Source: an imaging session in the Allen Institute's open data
# Stop-and-go vision: deep neurons of mouse V1 lose 40% of their response in a one-second pause to lick

This mouse had a habit. For about half of an hour-long visual task it sprinted, braked, licked a water spout and sprinted again, once every four seconds or so. The habit earned it little water, but it set up two experiments that nobody had planned. Running switched off and on hundreds of times while the pupil, the usual sign of arousal, hardly moved. And because each premature lick postponed the next change of picture, the same picture sometimes flashed for two minutes on end.

Excitatory neurons deep in the primary visual cortex (V1) were strongly affected by both. Their responses dropped within a fraction of a second of each stop, and faded slowly as a picture wore on. Whether the mouse was working for water mattered far less. A separate, smaller group of neurons fired in the gaps between pictures, and this group supplied most of the activity when there was nothing to see.

## The circuit and the experiment

V1 receives the eye's signals through the thalamus, chiefly in layer 4. Layer 5, just below, sends much of its output to the rest of the brain. The 95 cells described here lay in one plane, 350 by 400 µm, at a depth of 375 µm. That is roughly where these two layers meet, although the layer was not confirmed anatomically. The cells carried the calcium indicator GCaMP6f, which brightens when a neuron fires, and were imaged 31 times a second. Responses are given as fractional brightening (ΔF/F), or as firing inferred from it.

The mouse, a four-month-old male, was head-fixed on a running disc in the Allen Institute's change-detection task. One of eight natural pictures flashed for 0.25 s every 0.75 s, and licking when the picture changed brought water. A few flashes were left out. The mouse had trained on other pictures and had met these in only two earlier sessions. Five minutes of blank grey screen came before and after the task, and a 30-second film was shown ten times at the end.

Performance was poor. The mouse aborted 566 of 800 trials by licking early. In its three working spells it caught 27 of 44 changes (61%), but after a three-second wait it also licked at 48% of unchanged flashes. Outside those spells it caught 1 of 157. The run-and-lick cycle kept its 4.2-second period for more than a minute after the pictures ended, so it was largely self-timed.

Forty-four neurons, called **flash cells** here, fired selectively while a picture was on, on at least a tenth of the showings of their favourite. They reached half their response a median of 130 ms after picture onset. Sixteen **gap cells** were also selective, but fired more between pictures than during them, in at least a twentieth of the gaps after their favourite. The remaining 35 responded weakly or rarely.

## 1. A brief stop turns the visual response down

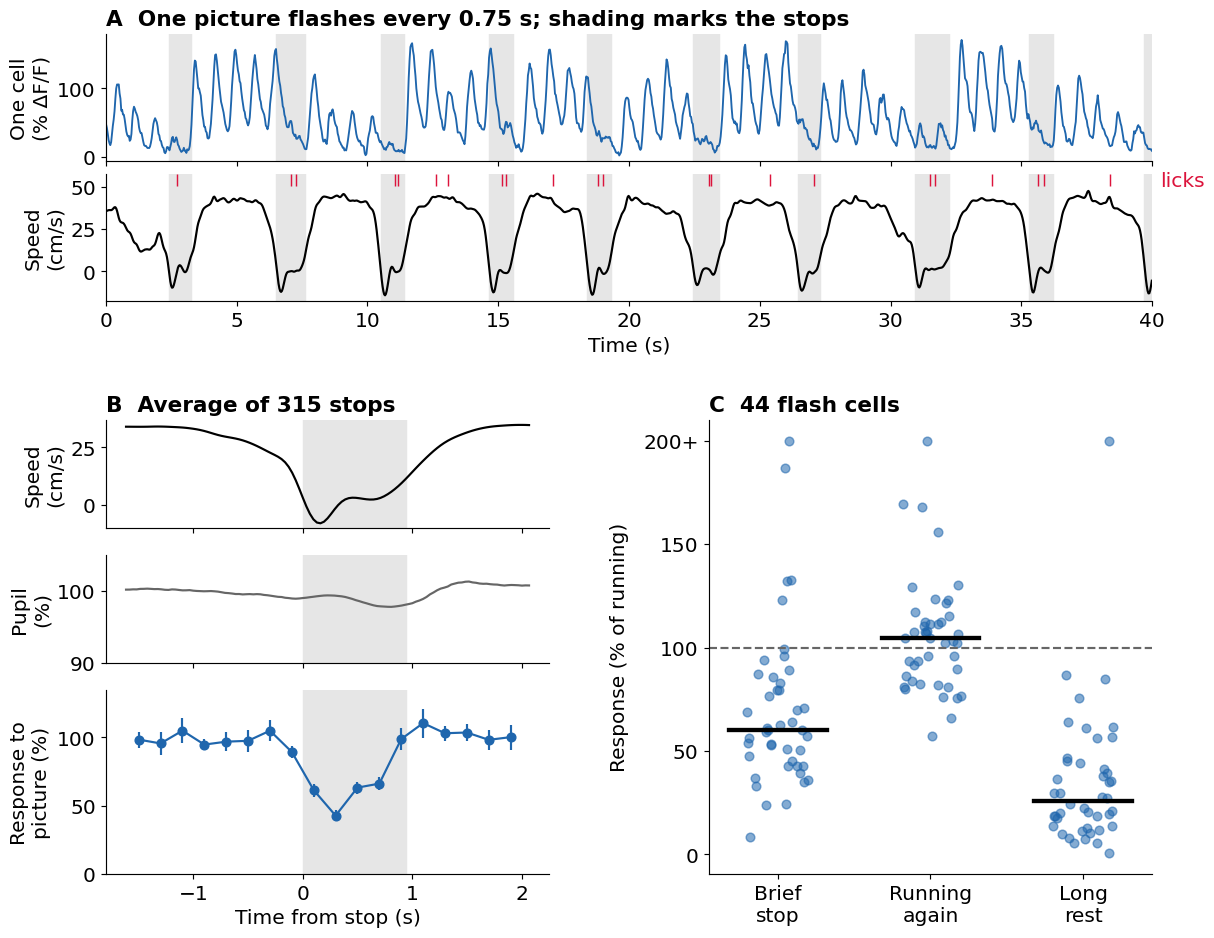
The mouse made 315 brief, unrewarded stops to lick, typically lasting 0.9 s. During them, 39 of the 44 flash cells answered their preferred picture more weakly than they had a second earlier. The median cell kept 60% of its response. Randomly shifted stop times never gave less than 88%.

The change was abrupt (panel B). Responses held steady as the mouse began to slow, fell to 43% about 0.3 s after it stopped, and were fully back by 0.9 s, when the disc had barely begun to turn again. Above about 10 cm/s, extra speed added nothing. Running acted more like a switch than a dial.

Long rests, which came mostly when the mouse had given up the task, cut deeper. After at least three seconds of stillness, 43 of the 44 cells were weakened, and the median cell kept only 26% of its running response (panel C). The pupil was then 14% narrower, whereas in a brief stop it narrowed by just 2%.

The obvious artefacts do not account for the brief drop. The eye jumped at about half of the stops, but responses fell at least as far when it stayed still, and allowing for gaze and pupil size still left a 39% loss. The cells did not slip out of focus, since nine in ten kept their resting brightness to within about 3%. Licking may contribute but seems not to be required: the rarer stops without licks reduced responses less, to 74%, and licks during running had no reliable effect. On the blank screen, 48 brief stops did not reliably lower overall activity. Flash cells were nearly silent there anyway, so a stop could either weaken their input or make them less excitable.

It is well established that running amplifies responses in mouse V1. It alters local inhibition in ways that depend on the visual context (Pakan et al., 2016), and it already affects the visual thalamus (Aydın et al., 2018). This session shows how quickly the amplification can be withdrawn and restored. My guess is that two processes add up: a fast one tied to movement, and a slower loss of arousal that deepens the effect during rest. Acetylcholine fits the slow part, because its cortical axons wind down gradually with the pupil after running ends (Reimer et al., 2016). The pupil lags such signals by half a second to a second, however, so a very brief dip in arousal could also explain the fast part.

## 2. Repetition strengthens some cells before it wears nearly all down

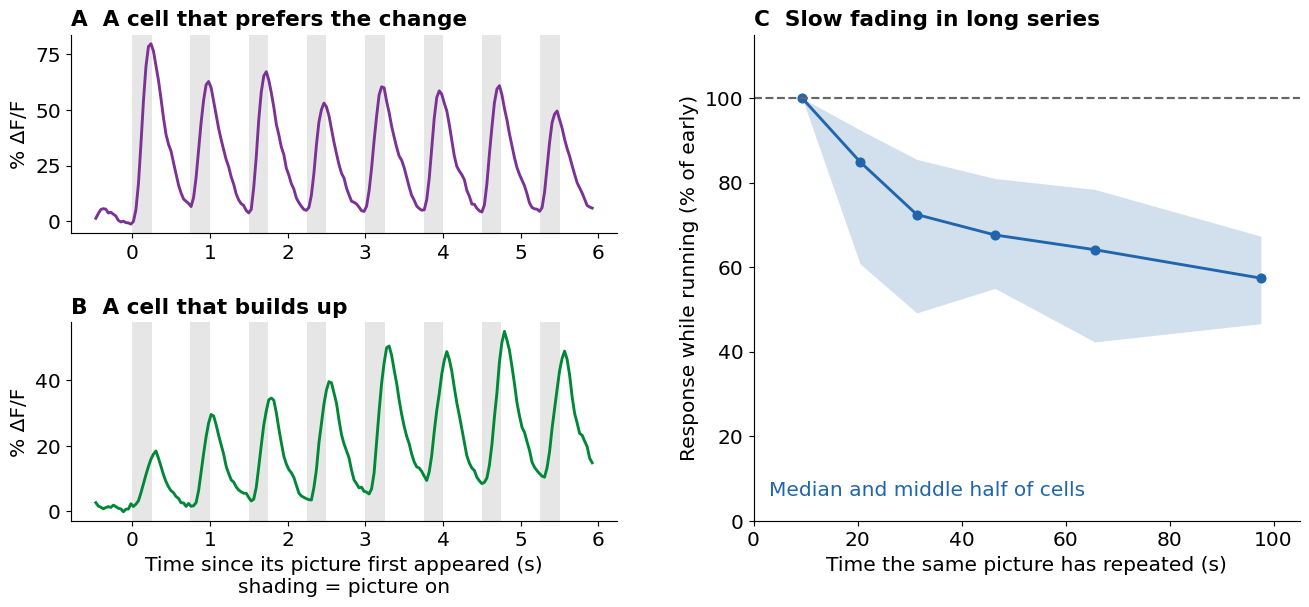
The standard result in this task is that a new picture evokes more activity than a repeated one. Depressing synapses could explain this, and would give the animal a short memory of what it has just seen (Hu et al., 2021). The population here followed that rule modestly. With the mouse running, a change evoked 16% more summed fluorescence than a repeat, and 40% more inferred firing. The neuropil, the mesh of axons and dendrites around the cells, responded 86% more.

Individual cells disagreed with one another. Eight flash cells preferred the first flash of their picture, typically by a factor of 1.4 (panel A). Nine did the opposite. Their first response was typically only 37% of what they gave a few flashes later (panel B). About two cells in all would pass this test by chance. Each cell tended to keep its style across separate sets of trials (rank correlation 0.6), and both styles occurred among cells preferring the same picture. Inferred firing tilted the count towards change-preferring cells, 20 against 7, so the existence of both kinds is firmer than their proportion.

A similar split is known in layer 2/3, where the balance between parvalbumin and somatostatin interneurons determines whether a pyramidal cell weakens or strengthens during a stimulus (Heintz et al., 2022). The same mechanism could operate at this depth. One kind of cell would then report that a picture has arrived, and the other that it has stayed.

Over longer times the disagreement vanished. Sixteen series lasted between 61 and 175 flashes. Beyond the fiftieth flash, 29 of the 31 cells that could be tested had weakened, to a median of 64% of their early response. Cells that had first built up faded too. Most of the loss came in the first 45 s (panel C).

This fading was measured during running only, and appeared in 14 of the 16 series, early and late in the session. It wore off slowly. In four series where the picture returned after two to three minutes, responses were back at 77–113% of their starting size, but in three where it returned within a minute, recovery was partial or absent. Slow synaptic depression or a slowly accumulating potassium current are plausible causes, and the recording cannot separate them. Even after fifty repeats, the cells still identified the picture on more than 90% of flashes.

## 3. A few cells carry each picture, and a film recruits others

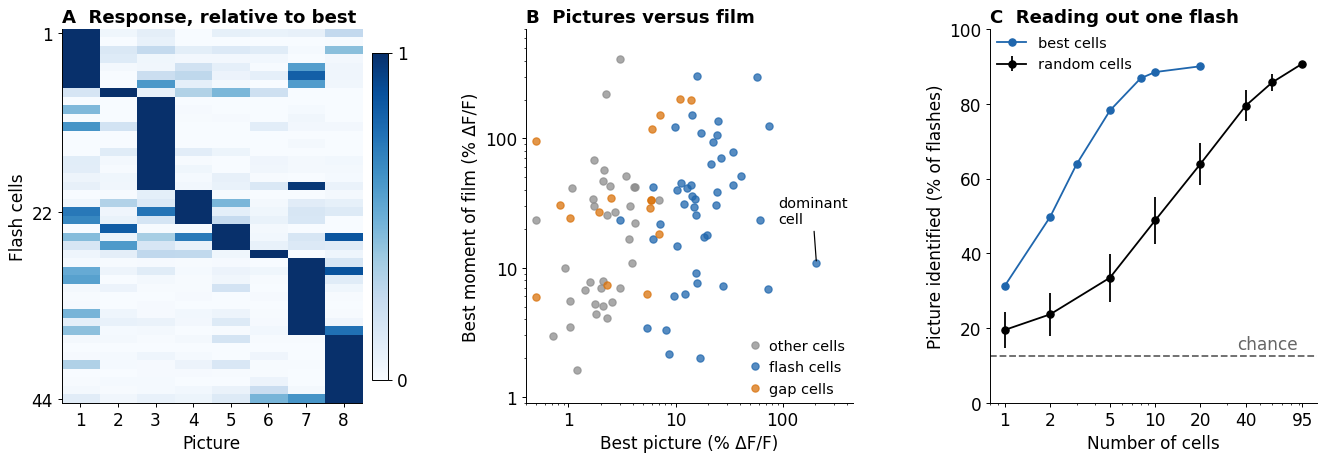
About five of the 95 cells were detectably active on an average flash. The typical flash cell fired on a third of the showings of its best picture. On separate trials, its second-best picture evoked only 19% as much firing. The pictures were unevenly represented: four of them were the favourites of 35 of the 44 flash cells, while two had just one cell each (panel A).

One large neuron stood far outside this pattern. It answered two pictures, and did so on 1,227 of their 1,234 showings, with a response 13 times that of the median flash cell. It supplied 18% of the whole population's fluorescence response across all pictures, and about 60% for its own two. Brief stops barely touched it, leaving 94% of its response. It may be a bursting layer 5 pyramidal cell driven close to saturation, but that is a guess. The indicator exaggerates bursts, and this was also the brightest cell in the field, so its share of the spikes was probably smaller.

Its dominance depended on the stimulus. Its response of about 200% ΔF/F to pictures shrank to 11% at the best moment of the film (panel B). Meanwhile 15 of the 35 weakly responsive cells followed the film reliably, with a median peak of 42%, against 2% for their best picture. In all, 48 cells repeated their film response well from one showing to the next, typically for less than two seconds of the thirty. Only two of the ten strongest picture cells were among the ten strongest film cells, although the two rankings were loosely related (rank correlation 0.32).

Many apparently quiet neurons could therefore respond strongly. A high firing threshold acting on selective input would produce this behaviour. The film also offered motion and many more scenes, and the pupil was wider during it, so the session cannot say which difference recruited them.

## 4. Eight well-chosen cells identify the picture, even when the mouse ignores it

From a single flash, the 95 cells identified which of the eight pictures had appeared 91% of the time, on trials not used to learn their preferences. Chance is 12.5%. Ten random cells reached 49% and forty reached 80%, but the best eight alone reached 87% (panel C above). Removing the dominant neuron cost only three points. The neuropil was informative too (83%), so some of the signal may come from neighbouring processes. Inferred firing, which discards the smallest signals, gave 80%. Concentration of picture information in a few strongly responding cells agrees with earlier work in mouse V1 (Yoshida and Ohki, 2020).

Stopping cost less in information than in response size. A simple readout fell from 97% just before a stop to about 82% during it and 65% in long rests. One that made better use of weak responses still scored 93% during stops and 82% in long rests. Running itself was harder to read from the cells than the picture was. Ten cells distinguished running from stillness 60% of the time, and all 95 managed 79%, against a chance level of 50%.

Engagement made little difference. While the mouse ran, accuracy was 98% in its working spells and 96% when it had given up. The cells identified the new picture on 96% of the 173 changes that the mouse missed, and on 93% of the 28 it caught. During running, their responses were about the same size on hits and misses, though only 12 hits were available for that comparison. The information was present in V1. Nine in ten misses came outside the working spells, so they probably reflect a lack of motivation more than a failure to see.

## 5. Gap cells fire after the picture has gone

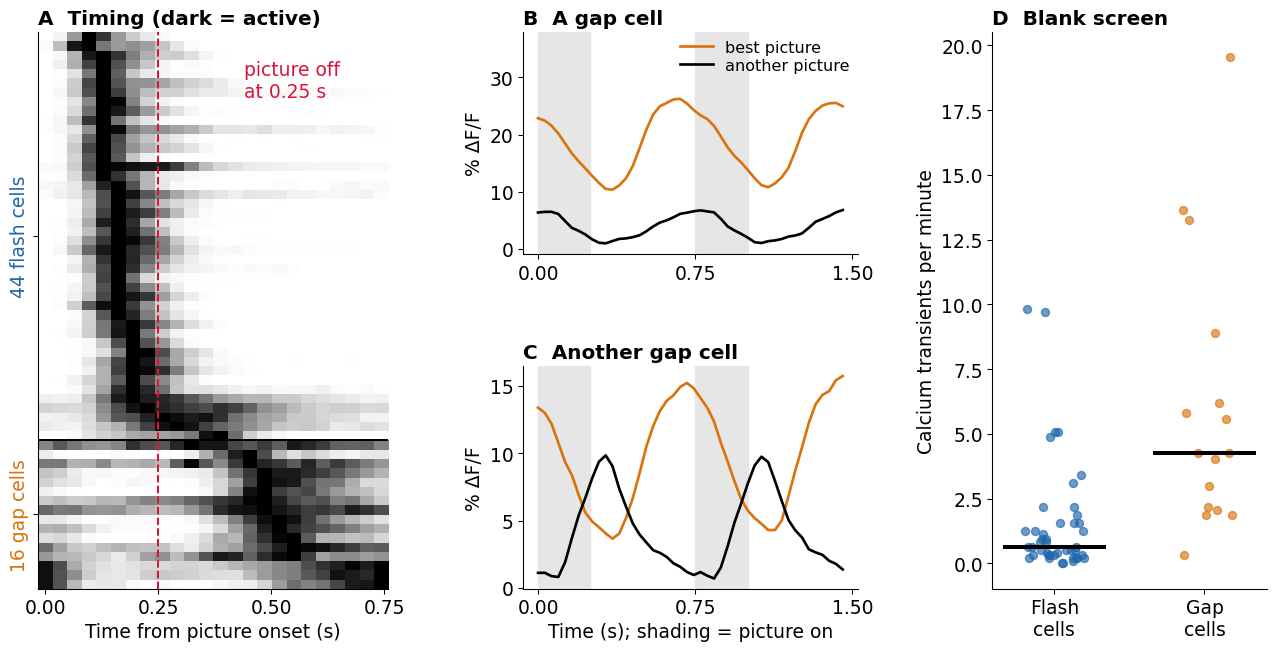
The 16 gap cells worked in alternation with the flash cells. Their firing peaked a median of 0.27 s after the picture disappeared. While the picture was on, they fired at only a fifth of their rate in the gap. Some were sharply timed, and a few were active almost throughout the cycle (panel A).

After most pictures they simply returned to about their rate on a steady blank screen. After its preferred picture, however, the median gap cell fired about four times as much as on the blank screen, and about three times as much as after other pictures (panel B). One cell fired during one picture and after a different one (panel C). Gap cells were also sensitive to stopping: all 16 fell during the brief stops, and their firing rebounded to about twice its earlier level as running resumed.

The grey interval thus held a weak trace of the preceding picture. Gap cells alone identified it on 24% of trials, where shuffled labels gave at most 16%. Lingering activity in flash cells did about as well, and the whole population reached 35%. This trace was largely a different pattern from the response to the picture itself, since a readout fitted to flashes scored under 20% in the gaps. When a flash was omitted, the trace faded towards chance about a second after the last picture. The omission itself excited no more cells than chance would predict. Electrical recordings in this task likewise found no distinct omission response in visual cortex (Nitzan and Buzsáki, 2025).

The simplest explanation is a rebound from picture-specific inhibition, or a response to the local contrast reversal when a picture gives way to grey. The trace lasts long enough to bridge the gap between flashes, but nothing here shows that the mouse used it.

## 6. Spontaneous activity belongs mostly to the gap cells

With only a grey screen in view, the median flash cell produced 0.6 calcium transients a minute, and the median gap cell 4.2 (panel D). During the task the two groups were equally busy, at 5.7 a minute each. Gap cells, one sixth of the population, supplied 64% of all inferred firing on the blank screen, or 50% with the most active cell left out.

Some such difference is expected, since the gaps are themselves a grey screen. Across all 95 cells, spontaneous activity predicted activity in the gaps (rank correlation 0.69), yet said almost nothing about a cell's best response to a picture (0.07).

Nor did spontaneous activity clearly rehearse the pictures. Flash cells that shared a favourite were barely more correlated on the blank screen than those that did not (0.018 against 0.016). Pairs that fluctuated together during the task showed only a slight tendency to do so on the blank screen (rank correlation 0.06). Ten minutes of such sparse firing could hide weak or rare replay.

A plausible reading is that gap cells sit close to threshold and are held down when a picture recruits inhibition, while flash cells sit far below it and need well-matched input. Nitzan and Buzsáki (2025) also found higher spontaneous rates in picture-suppressed cells, which were commoner in deep layers. Whether the two groups here are different cell types is unknown. They did not differ detectably in size.

## 7. Neighbours do not share their preferences

Flash cells with the same favourite picture lay on average 151 µm apart, and those with different favourites 154 µm apart. Similarity of tuning, whether to pictures or to the film, had no reliable relation to distance. Gap cells were scattered among the rest. This is the intermingled arrangement usual in rodent V1.

Neighbours shared little moment-to-moment activity either. On the blank screen, correlations in inferred firing averaged 0.04 for cells 20–50 µm apart and 0.01 beyond 200 µm. That gradient may be stray light from the neuropil, because it all but vanished in fluorescence cleared of that signal (0.019 against 0.014). Trial-to-trial correlations in the task fell from 0.028 to 0.015 over the same range, which could reflect either shared local input or remaining stray light.

## How far this goes

These findings come from one plane in one mouse with an unusual routine. Silent neurons are invisible to the method, weak firing is under-counted, and a few of the outlines may be thick dendrites. No interneurons or inputs were recorded, so every mechanism above is an inference. The firmest result is that the same cells, shown the same picture, gave responses that differed three- to fourfold between rest and running, and changed by 40% from one flash to the next when the animal paused to lick. Any area that reads their output has to tell those changes apart from changes in the world.

